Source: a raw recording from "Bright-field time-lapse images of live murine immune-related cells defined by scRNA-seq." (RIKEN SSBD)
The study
Single live mouse cells were filmed in bright field, then isolated by an automated cell picker and profiled by single-cell RNA sequencing, which gave each cell its type. One set covers three cell lines (T cell, leukemia, hematopoietic progenitor), the other primary blood CD4+ T, CD8+ T and B cells.

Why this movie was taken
It is one of many single-cell recordings made so that live images could be paired with a sequencing-defined type; it was not chosen for any event. This cell was assigned to the leukemia line; the lines were imaged as a mixture (inferred from the file name). One panel, greyscale transmitted light, one focal plane, Nikon Ti2-E, 20x objective. There is no reporter: brightness is optical contrast and depends on focus. 30 frames, 1 min apart, 0 to 29 min; none dropped or averaged. The field is a 32 x 32 µm crop, enlarged 4x to 0.08 µm per pixel, with fixed contrast. It appears re-centred on the cell each frame (inferred), so travel cannot be read and surroundings may shift. Any other cell in view is of unknown type. No treatment or control is recorded; medium, temperature and substrate are unknown.

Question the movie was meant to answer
What do the outline, internal texture and any extensions of this cell look like over 29 min, and do they change?

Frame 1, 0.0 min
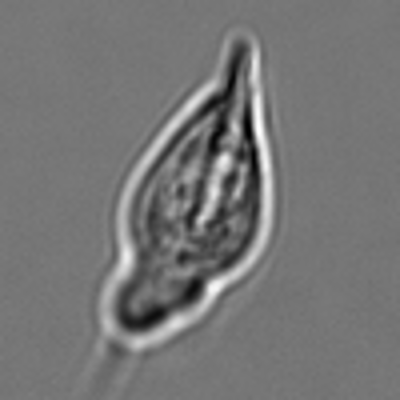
This mouse leukemia-line cell, a blood-derived cell that would be close to round if unattached and unpolarised, is stretched along one axis to roughly 25 µm, with a body about 12 µm wide. In other leukocytes, shape like this comes from the cortex: actin polymerisation pushes out lobes at one end, myosin II contraction squeezes the other, and adhesions hold stretched regions in place. The movie asks whether this cell keeps its shape or remodels it over half an hour, as a visible counterpart to its sequencing-defined identity.

The cell is now clearly polarised. One end narrows into a stiff-looking process, which could be a uropod-like tail or an adherent protrusion. The opposite end carries a blunt lobe with a smoother interior than the body, as expected of cytoplasm that excludes large organelles, so it is probably a pseudopod or a bleb. A faint strand runs from this lobe out of view, perhaps a thin process or a retraction fibre, so front and rear cannot yet be assigned.

The granular body probably holds the nucleus, surrounded by mitochondria and vesicles. The bright lengthwise streak may be a nuclear fold or aligned organelles; without a label, neither is established. The continuous outline gives no sign of lysis.

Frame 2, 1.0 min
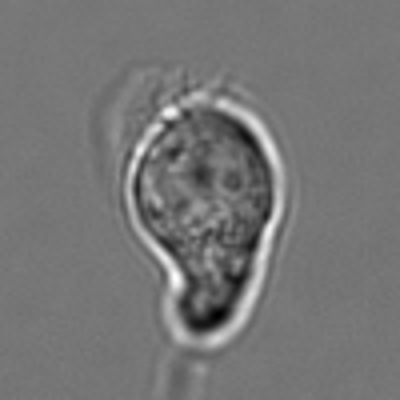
The cell has rebuilt one end within a minute. Its narrow process is gone, replaced by a rounded dome bordered by a faint, ruffled veil reaching about 3 µm outward, and total length has dropped from about 25 to 20 µm. The veil is probably a thin, actin-driven lamella, with the process retracted or spread into it; an out-of-focus remnant of the process is also possible. Against the faint static texture of the dish, the body shifts about 9 µm, roughly toward the flank that carries the veil, while the lobe end moves only about half as far. The body has therefore swung more than its rear, which makes a front at the dome and a contractile, perhaps attached, uropod-like rear at the lobe likelier than my earlier pseudopod reading.

The cytoplasm has reorganised too. The lengthwise streak has vanished, so it probably reflected folding or alignment in the stretched body. A smoother region with dark spots, perhaps nucleus and nucleoli, now fills the dome, while granular material extends toward the lobe, resembling the organelle-rich rear of other migrating leukocytes.

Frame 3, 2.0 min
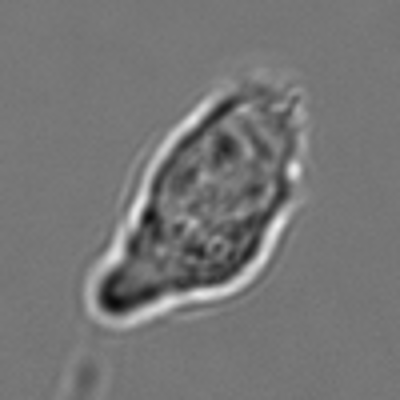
The cell keeps its polarity but swings its long axis by roughly 40 degrees and re-lengthens to about 23 µm. Against the dish, the body moves some 10 µm away from the flank that carried the veil, back to about where it was two minutes earlier, while the rear moves about 6 µm; this sway of the body, larger than that of the rear, accounts for much of the turn. The broad veil has largely disappeared from its earlier flank, and fine, irregular ruffles now border the front tip and the opposite shoulder, so actin assembly has probably shifted across the leading edge as well. The persistent ruffled end and tapered lobe strengthen the front-rear assignment.

At the rear, the lobe stays attached to a faint strand that now looks beaded beyond a thin neck. This suits a stretched membrane tether or retraction fibre, probably anchored outside the focal plane, but neither adhesion nor pinching-off is proven.

The smoother region with dark spots, perhaps nucleus and nucleoli, remains forward of the granular cytoplasm, where a ring roughly 2 µm wide is probably a vesicle. The lobe's tip now looks clearer of granules, so organelles crowd just behind the presumed nucleus rather than filling the tail.

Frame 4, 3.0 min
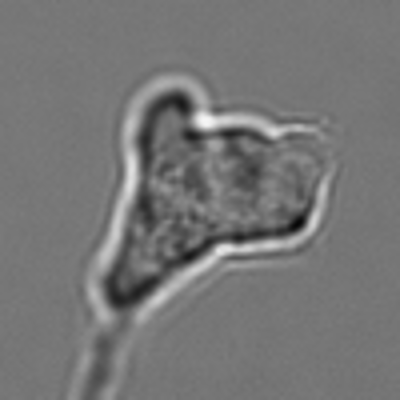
The cell has replaced its single front with two competing protrusions, becoming three-cornered within a minute. A broad arm, roughly 8 µm wide, now extends sideways and fades at its tip, as a thin lamella would, while a blunt lobe about 5 µm wide projects at a steep angle to it. The lobe's smooth, organelle-poor interior suits an actin-filled pseudopod or a bleb. Against the dish, the whole cell, rear included, has advanced about 6-7 µm, closer to the lobe's direction than the arm's, so the lobe is not just a side branch. The concave edges between corners suggest cortical tension.

The tail now runs into a continuous process with a core about 1.5 µm wide. I earlier favoured a membrane tether or retraction fibre, but a cytoplasm-containing tail now fits better; a focus change could account for part of its earlier faintness. It trails behind the advance, which supports its end as the rear.

Granules remain toward this rear and the lobe's base. The smoother, dark-spotted region extends into the arm, so the nucleus, if correctly identified, may be following that front; the ring-like vesicle can no longer be identified.

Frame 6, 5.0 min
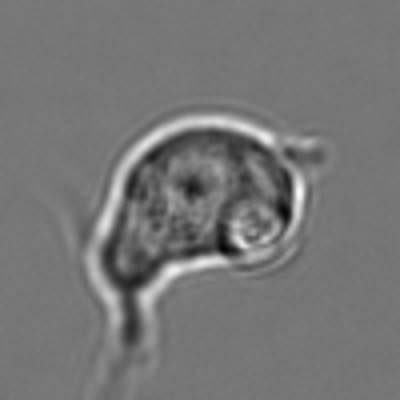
The cell resolves its two-front competition: its body flows into the blunt lobe first, then the arm spreads and collapses. By 4 min the lobe has merged into a smooth dome whose margin stands within about 1 µm of the lobe's former tip, while the body's bulk moves 2-3 µm toward it and the rear tip about 4 µm, so the lobe is filled rather than withdrawn. The arm's thick part has drawn back 2-3 µm but carries a thin, ruffled veil reaching about 5 µm outward, probably an actin-driven lamella. A minute later the veil is gone, leaving a rounded front with a stub about 3 µm long, and the rear has hardly moved. Actin assembly has probably stopped there, allowing cortical tension to round the cell.

A ring-like body about 4 µm wide appears beside this collapsed front. Ruffle closure could trap fluid as a macropinosome, but its textured interior also suits a bleb or folded protrusion above or below the focal plane.

The tail persists, briefly widening with a bright bead, perhaps a vesicle or membrane swelling, before its neck narrows again. A paler region with one dark spot, probably nucleus and nucleolus, lies within the dome, weakening my suggestion that the nucleus was following the arm.

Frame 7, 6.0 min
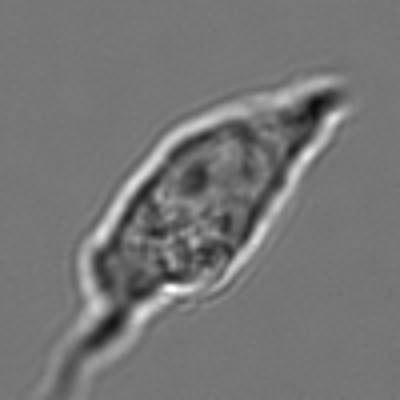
The cell repolarises within a minute of its front collapsing, pulling from a compact dome into a spindle and setting off. Against the dish, the front tip reaches about 12 µm farther and the body's centre moves 7-8 µm, while the rear follows less far, so from tail neck to front tip the cell lengthens from roughly 17 to 26 µm. The new tapered front emerges near the former stub, so actin assembly probably restarted there rather than stopping for good, as I suggested. Its tip fades without a closed outline, as a thin or out-of-focus edge would. The tail now lies nearly in line with the body, suggesting tension between a leading front and a lagging rear, although anchorage remains unproven.

The pale region is clearer, with a compact dark spot about 2 µm across, strengthening the nucleus and nucleolus reading. Granules, probably mitochondria and vesicles, crowd between it and the tail.

The ring-like body is gone as a distinct structure. A bulge with a doubled contour now sits farther back along the same flank, favouring a fold or bleb carried rearward over a macropinosome, though their identity as one structure is uncertain.

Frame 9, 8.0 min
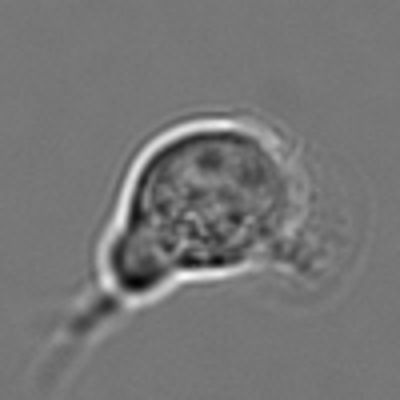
The cell abandons its spindle by drawing its body and rear forward into the front, then rebuilds that front as a spreading veil. Against the dish, the rear advances about 7 µm and the body's centre 5-6 µm by 7 min, while the leading margin stays within about 2 µm of where the tip had reached. The tip was therefore filled rather than lost, and the body has rounded and widened from roughly 11 to 13-14 µm beneath a dome bearing finger-like ruffles about 4 µm long. This suits rear retraction, probably myosin-driven, behind a front that held its ground, with actin still assembling in the folds. A minute later travel has almost stopped, and the ruffles give way to a thin, probably actin-driven veil along an adjacent flank, granular at one corner; the faint outer arc may be its margin or a defocus halo.

The rear swelling merges into the tapering body at 7 min, then bulges out again ahead of the narrow tail at 8 min, suggesting shifting contraction or pressure. The tail persists throughout.

The presumed nucleus stays in the dome, its dark spot blurred and then clearer, while granules crowd the opposite flank and reach the veil's base, so they are not confined to the rear.

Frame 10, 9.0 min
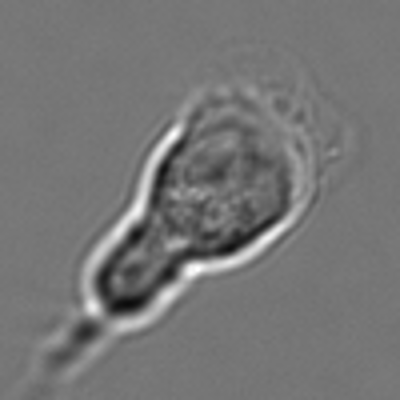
The cell realigns front and rear along one axis without travelling: its veil moves from the flank to cap the end opposite the tail, and tail neck to front lengthens from roughly 18 to 22 µm while the body's centre shifts less than 1 µm over the dish. The front's bright outline gives way to layered ridges and a faint margin 3-4 µm beyond, as expected if actin assembly spreads a thin, folded lamella there, although defocus could add some arcs.

Behind it, the rear swelling has stretched from about 4-5 to 8 µm behind a broad waist. Its tip slips back 2-3 µm toward the tail, so the lobe lengthens by being pulled or squeezed backward rather than by the nuclear region moving ahead; tension in the tail or a contractile cortical ring could do this. The lobe now holds a dark-cored body, probably a vesicle or organelle, and texture continues through the waist, so its cytoplasm remains connected to the body.

The presumed nucleus stays forward, its dark spot broader and less distinct. Granules again lie mainly behind it, restoring the front-to-rear order. The beaded tail persists, now nearly in line with the body, consistent with tension along the cell.

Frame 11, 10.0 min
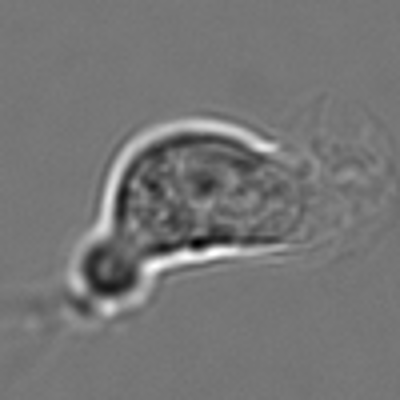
The cell steers and spreads its front while its rear draws in. The veil swings by about 30-40 degrees and now reaches roughly 7 µm beyond the thick body, about twice as far as before, with fine folds and a pointed corner. Actin assembly has probably shifted along the front edge and extended a thin lamella. One flank is nearly straight and the other strongly domed, which suits uneven cortical tension during a turn, although pivoting about the tail could contribute.

The rear lobe shortens from about 8 µm to a rounded knob of 5-6 µm. Some of its cytoplasm has probably been squeezed or drawn into the body, favouring a lagging rear that catches up over a ring pinching it off. The dark-cored body can no longer be identified. Beyond a short dark neck, the tail fades into faint diverging lines, perhaps thinning into retraction fibres or leaving focus.

The presumed nucleus, its dark spot compact again, now sits mid-body with granular cytoplasm on both sides, so the front-to-rear order has loosened.

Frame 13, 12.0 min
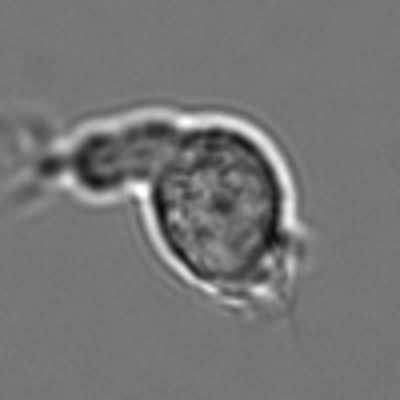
The cell breaks into fast travel, its body moving up into the ground its lamella had covered. By 11 min the body has advanced about 7 µm and the veil has gathered into a dense spike about 6 µm long, whose tip lies no farther back than the lamella's edge had reached, so the sheet folded while the body filled in behind it. A minute later the cell has gone about 12 µm more, roughly along the line the spike pointed, and shows only fine ruffles reaching 2-4 µm beyond a compact, oval body. Actin assembly has probably continued at the moving front, with contraction bringing the rear along.

Front and rear axes swing the same way by roughly 50-60 degrees, mostly between 11 and 12 min. The rear follows by about 18 µm over the two minutes, so this turn comes from a trailing rear realigning behind a curving path, rather than from the cell pivoting on the spot.

The rear lobe, still a knob at 11 min, stretches to about 8 µm as the body runs ahead, while the bulky presumed nucleus, its dark spot still central, stays in the body. The tail now splits into two diverging strands, each with its own dark core at 11 min, so it is probably branched or paired rather than the edges of one broad sheet.

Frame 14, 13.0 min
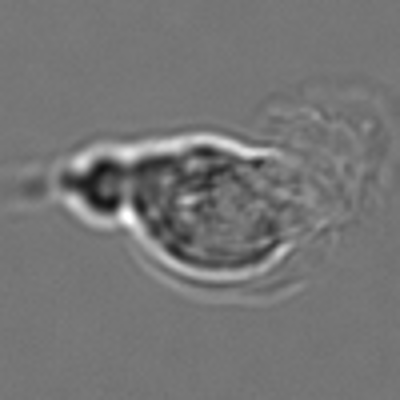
The cell launches its largest front yet and straightens as its rear catches up. Within a minute, the small ruffles give way to a fan about 8 µm long and 15 µm wide, and the distance from tail neck to front grows from roughly 20 to 26 µm. Its low contrast and fine creases suit a thin, folded lamella, probably driven by branched actin assembly. The body still advances about 6 µm in its old direction, while the new fan points roughly 60 degrees away from the former ruffles; this reorientation therefore begins in the front, before the body's path follows it.

The rear moves about 7 µm over the dish, slightly more than the body, and its lobe shortens from about 8 to 5 µm, probably as contraction or front tension brings it up behind the nucleus. Its repeated stretching and shortening favours a lagging, elastic rear over pinching-off. The tail's diverging lines give way to one strand with a dark core, so its branches may have come together, or one has been released or left focus.

Granules gather behind a smoother region, probably the nucleus, restoring front-to-rear order, although its central dark spot is no longer distinct. The faint arc along one flank may be a thin membrane sheet or a defocus fringe.

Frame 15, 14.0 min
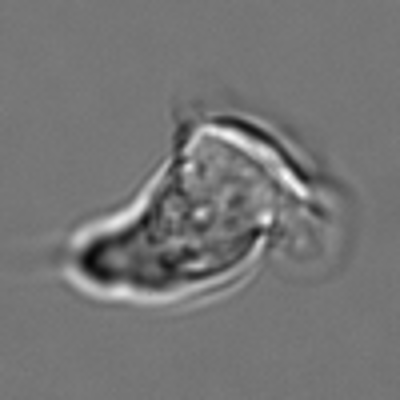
The cell holds its rear still and swings its body toward the fan, drawing in the sheet and merging the rear lobe with the body to become a wedge. Against the dish, the body's centre moves almost 5 µm toward the fan's side while the rear tip shifts only about 1 µm. From rear to front veil it shortens from about 26 to 23 µm, as thick cytoplasm moves up and the sheet's edge draws back about 3 µm. Along the front, a dense ridge roughly 10 µm long replaces much of the thin sheet, probably lamella folded back or lifted as adhesion was lost. Only a rounded veil reaching 4-5 µm remains at one corner, so actin assembly may now be confined there, though a bleb could look similar. The short dark spike at the opposite corner may be a ruffle or retraction fibre.

The waist has opened into a broad taper, supporting a lagging rear over pinching-off; contraction probably returned its cytoplasm to the body. The beaded neck is gone and the tail is reduced to faint parallel lines, so it is less stable than I suggested, unless it has left focus.

A smoother region with several dark spots, probably nucleus and nucleoli, lies against the broad front, with granules behind and along one flank.

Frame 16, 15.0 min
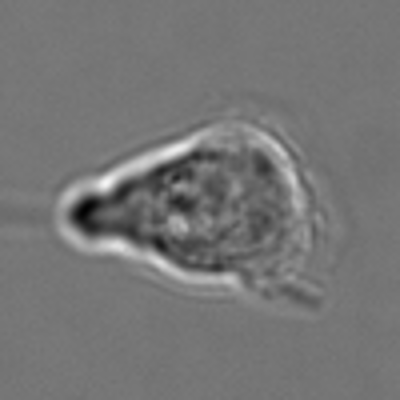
The cell consolidates its divided front into one dome and lines it up with the tail, turning the lopsided wedge into a nearly symmetrical teardrop about 20 µm long and 13 µm wide. The dense front ridge gives way to a smooth, thin rim, with fine ruffles reaching only 1-3 µm beyond it. The folded lamella has probably been absorbed or flattened, while weak actin assembly spreads along the whole front, so its confinement to one corner was brief at most. The rounded corner veil is replaced by a narrow spike projecting about 4 µm, more like a folded veil remnant or retraction fibre than a bleb; the opposite spike is gone.

The rear narrows to a knob about 5 µm wide, probably through cortical contraction pushing cytoplasm forward. The faint tail persists in line with it, its core darker, so it had probably lost focus rather than disappeared.

Granular texture now reaches into the front, and the presumed nucleus has no clear boundary, perhaps because organelles overlie it or it has moved out of focus.

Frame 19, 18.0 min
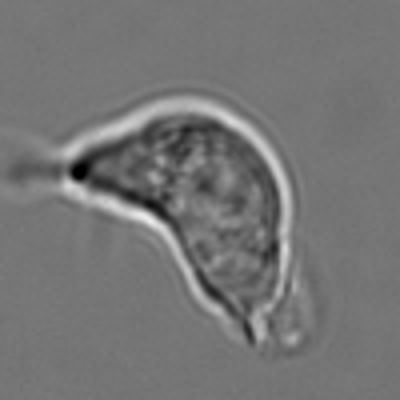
The cell turns by resetting its front, sending out a thin arm to one side and then moving its body into it. By 16 min the ruffles and spike are gone from a smooth dome about 13 µm wide, with a doubled ridge along one flank that is probably folded lamella. A minute later a pale, creased sheet curves away, and the cell lengthens from roughly 20 to 24 µm. By 18 min textured cytoplasm fills much of this arm, leaving only a small veil and a dark, spike-like fold at its tip.

The front now bends about 60 degrees from the tail axis, which hardly turns. This suits steering by actin assembly, with contraction driving cytoplasm forward. The rear knob supports that reading, tapering to a point with a dark bead about 1.5 µm wide, though front tension could also stretch it.

The presumed nucleus, a paler region with dark spots, probably lies near the bend, with granules mainly behind it. The tail persists, faint and partly out of focus.

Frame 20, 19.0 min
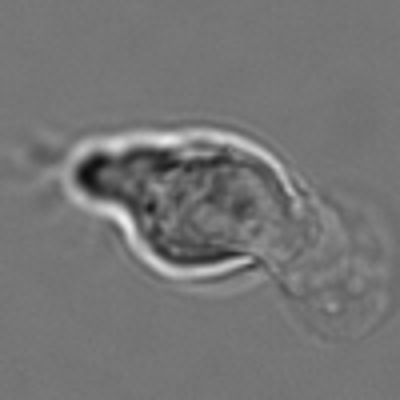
The cell spreads its longest front so far and partly undoes its turn. The dark spike and small veil give way to a broad sheet about 10 µm long, stretching the cell from rear knob to front margin to about 28 µm. Its low contrast, fine ridges and thin margin suit a flattened lamella, probably driven by branched actin assembly; the few bright spots in it may be vesicles or small folds. The body's bright outline stops where the sheet begins, so thick cytoplasm grades openly into it. The front now bends only about 30-40 degrees from the tail axis, so the arm was a transient direction, its cytoplasm flattened or drawn back rather than advancing steadily, as I implied.

The pointed rear rounds into a dark-capped knob about 5 µm wide behind a partial waist, as a contracting or recoiling rear would. Beyond it the tail is only faint, diverging lines, released or out of focus. The pale, dark-spotted presumed nucleus lies near the sheet's base, with granules mainly behind.

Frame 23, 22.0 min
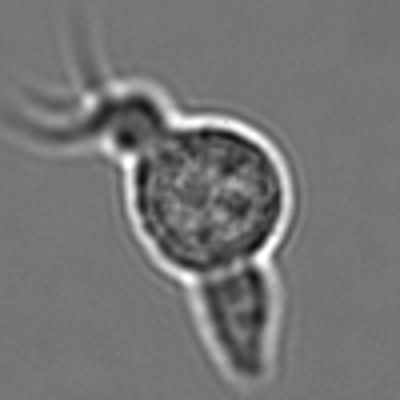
The cell again splits its front between rival protrusions, then drops one, lets go at the rear and moves toward the other. By 20 min the broad sheet has collapsed into a blunt wedge edged by fine spikes, probably retraction fibres or filopodia. A minute later two arms point in opposite directions across the tail axis, spanning at least 26 µm, which suits separate sites of actin assembly pulling a tense cell into a triangle while its rear still holds its place on the dish.

By 22 min one arm is gone and the body is a near-sphere about 12 µm across. It has moved about 7 µm toward the surviving arm, now a veil-less cone about 9 µm long, and the rear knob, which shifted less than 1.5 µm between frames since 18 min, follows by about 3 µm. The rounding therefore probably combines cortical tension with release of the losing arm, and the cone marks the new direction of travel. Rounding this fast, with processes kept and the cell in motion, does not suit mitotic entry.

The rear knob now leads to two clearly separate processes, the second only hinted at in the two previous minutes. Granules, rearward at 21 min, now fill the thicker body and obscure the presumed nucleus.

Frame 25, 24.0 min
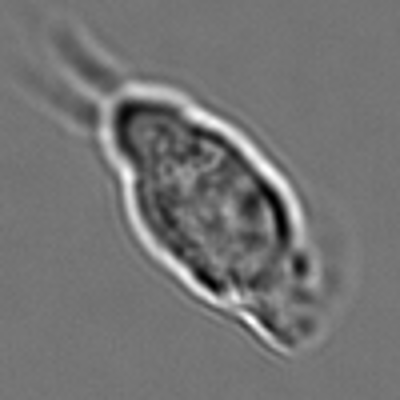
The cell makes its fastest run, travelling where the cone had pointed. Against the dish it moves about 7 µm by 23 min and a further 16 µm by 24 min, its rear trailing behind, so that arm was the leading protrusion. At 23 min the cone becomes a pale, creased veil with a dark fold at its tip, probably a lamella spread by actin assembly. By 24 min the body has stretched into a spindle, with a faint margin reaching about 3-4 µm beyond it; its front has outrun its rear, probably because actin-driven protrusion is briefly faster than rear retraction. This quick return to polarity further disfavours mitotic rounding.

At 23 min a smooth, granule-free crescent about 2 µm deep swells from the rear flank, then disappears within a minute. This suits a bleb, where pressure lifts membrane from the cortex before actin and myosin pull it back, although a small lamella could look similar.

The rear knob broadens into the body, and its two processes now run nearly parallel in line with it, back along the route just taken, as trailing tails or retraction fibres under tension would. Granules crowd the rear again, while a paler, dark-spotted region, probably nucleus and nucleoli, lies forward.

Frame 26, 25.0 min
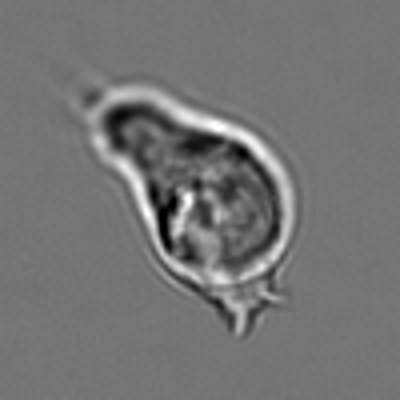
The cell loses its spindle because its rear catches up with a halted front. Against the dish, the rear advances about 7 µm and the body's centre 5-7 µm, while the leading margin gains only about 2 µm, so the thick body shortens from about 25 to 20 µm by rear retraction, probably myosin-driven, rather than by the front pulling back. Rho signalling is needed for T cells to detach their rear in this way (PMC2808253). The pale veil gives way to a smooth dome with two or three spiky projections reaching up to about 4 µm beyond it. These are more likely folded lamella remnants or retraction fibres than new filopodia, since they stand where the veil was.

The rear narrows again into a knob about 5-6 µm wide behind a partial waist, suggesting local contraction. Its two processes fade to one faint trace with a dark bead, released or out of focus.

A bright streak about 4 µm long appears beside a dark band along one flank, probably a fold in the surface or nucleus. Stretching is therefore not needed for such a streak, as I had suggested early on. A rounded, finely textured region beside it is probably the nucleus.

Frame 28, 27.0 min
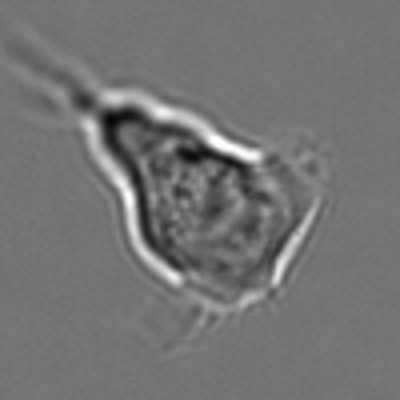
The cell rounds up and then rebuilds a broad front, repeating its collapse-and-spread cycle while it stands nearly still, its rear held within about 1.5 µm on the dish. By 26 min the front spikes have shrunk to a flat fold about 3 µm long on a nearly spherical body 12-13 µm across, and the front margin has drawn back about 2 µm, as expected if cortical tension outweighs front adhesion. A minute later the front is blunt and angular, with faint veils at opposite corners, one granular and one trailing a fine strand. Actin assembly has probably restarted at both corners, while the straight, bright edge between them suggests a taut or lifted margin.

The rear knob is sharply set off from the rounded body and clear of granules at 26 min, then reopens into a broad taper, again favouring reversible squeezing over pinching-off. The tail returns as a long, dark-cored process, joined at 27 min by a fainter second strand beside it, so the two processes had probably left focus rather than been released.

The bright streak is gone within a minute, suiting a transient fold. Granules cluster toward the rear and one flank, while the presumed nucleus, with blurred dark spots, probably lies mid-body.

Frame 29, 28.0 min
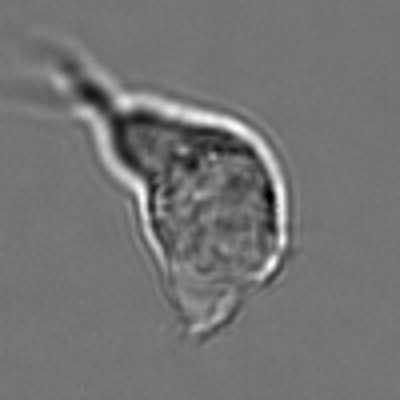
The cell loses both of its front corners and starts to fall back toward its rear. Against the dish, the body's centre recoils almost 3 µm and the front margin 2-3 µm, while the rear corner hardly moves, so cortical tension now outweighs front adhesion. The corner with the granular veil is sealed by a smooth, bright, convex edge, as expected if actin assembly stopped there and tension rounded the margin. Near the other corner, the faint veil and strand give way to a blunt lobe about 5 µm wide and 4 µm long. Its granule-free interior, open base and curved marginal ridge suit a small lamella better than a bleb, and during a recoil it is more likely folding back than growing. The lobe bends the front roughly 50 degrees from the tail axis, but the cell is not advancing along it, so this is a change of shape rather than a completed turn.

The rear stays smooth and granule-poor, newly indented along one flank, suggesting local contraction. Its neck is longer and darker, with a bead, and probably holds cytoplasm under tension; two strands diverge beyond it. Granules persist along the indented flank, while mottled texture hides the presumed nucleus.

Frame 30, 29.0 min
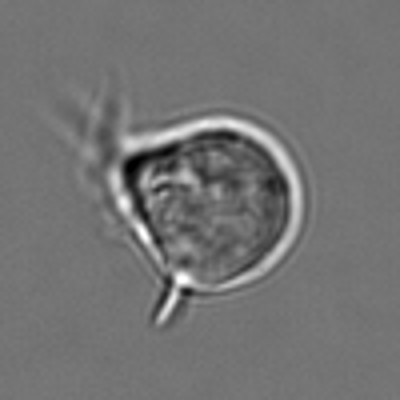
The cell collapses its front again and rounds up against its stationary rear, ending the movie in the contracted phase of its cycle. Against the dish, the front margin draws back about 5 µm and the body's centre about 3 µm, while the rear corner moves less than 2 µm. The blunt lobe gives way to a rigid-looking spike about 4 µm long and 1 µm wide, which suits a lobe already folding back. Lost front adhesion probably let the lamella fold into this spike while cortical tension rounded the body to roughly 13-14 µm across. A nearly straight flank links the spike to the rear corner, suggesting a margin stretched between two holding points.

The rear lobe has merged into the body, which has settled back onto it. The dark neck is replaced by two faint, diverging processes, again two rather than one; their cores may have emptied or left focus. Bright and dark folds or organelles cluster at the rear corner, while mottled cytoplasm still hides the presumed nucleus.

Over 29 min the cell travels about 60 µm net in bursts, its front repeatedly rebuilt and its tailed rear held in place and then brought along. The continuous outline still gives no sign of lysis, and no division occurs.

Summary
This leukemia-line cell crawls in a stop-and-go fashion, building and losing a front while its rear holds, then lets go and follows. Faint static texture in the dish shows a net travel of about 60 µm in 29 min, with steps of up to 16 µm in a minute. Rear and body advance in bursts at about 5-7, 10-13 and 21-25 min. Between them the rear stays within a few micrometres (8-10, 13-21 and 25-29 min) while thin sheets, probably lamellae driven by branched actin assembly, spread and then fold into ridges or spikes. Some shortening is the rear catching up with a front that held its place (7 and 25 min); at other times the front itself draws back (20, 26 and 28-29 min), probably because adhesion fails and cortical tension takes over. When two protrusions compete at 21-22 min, the cell keeps one and its path turns toward it. In neutrophil-like cells, too, Arp2/3-dependent lamellar protrusions make turning more frequent (PMC5614560). Length varies from about 28 µm at 19 min to a near-sphere about 12 µm across, with processes, at 22 min.

The trailing end keeps a tail and usually a knob that stretches, shortens or merges with the body, as a contractile, uropod-like rear would. Granules usually lie between a paler region, probably the nucleus, and this rear. No division or lysis is seen. Actin, myosin and adhesion are inferred, not labelled.

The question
Yes, the outline, texture and extensions all change, often within a minute. The outline shifts between tapered (0 min), spindle (6 min), fan-fronted (13 min), round with a cone (22 min) and round with a spike (29 min). Extensions include veils, lobes, spikes and a tail that fades at times but returns. Texture is clearest at 6 min, when a pale region with a dark spot lies ahead of granules; at 22 and 29 min mottling hides it.

The movie answers clearly for outline, large extensions and travel, but only partly for texture and thin processes, which depend on one focal plane. This behaviour does not define the leukemia line: of three other cells of that line, one is equally mobile, with veils and a rear knob, and two stay round and still. Two T-line cells stay roundish with small bulges and move less.

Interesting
1. The rear stays put for minutes and then advances by 20 µm or more in a burst. Rear adhesions may hold until Rho and myosin II release them, as T-cell rears need Rho to detach (PMC2808253); alternatively, the tail is an elastic tether that the front periodically overpowers. The pattern is clear, its cause uncertain. Substrates of different adhesiveness, an adhesion reporter, and Rho-kinase or Arp2/3 inhibition would separate these.

2. The tail looks like one dark-cored process at 6 and 26 min and like two at 11, 22, 24 and 27-29 min. It could be branching cytoplasm, membrane tethers or retraction fibres left along the route. I am confident that something persists there, but not of its structure. A membrane dye with z-stacks, actin and tubulin labels, and laser cutting would test structure and tension.

3. The rear knob swells and shrinks behind a waist without separating, stretching to about 8 µm both during a pause (9 min) and during a run (12 min). Contraction may move cytoplasm reversibly, or the nucleus may limit its flow; confidence is moderate. Imaging labelled myosin, nucleus and cell volume together would tell.

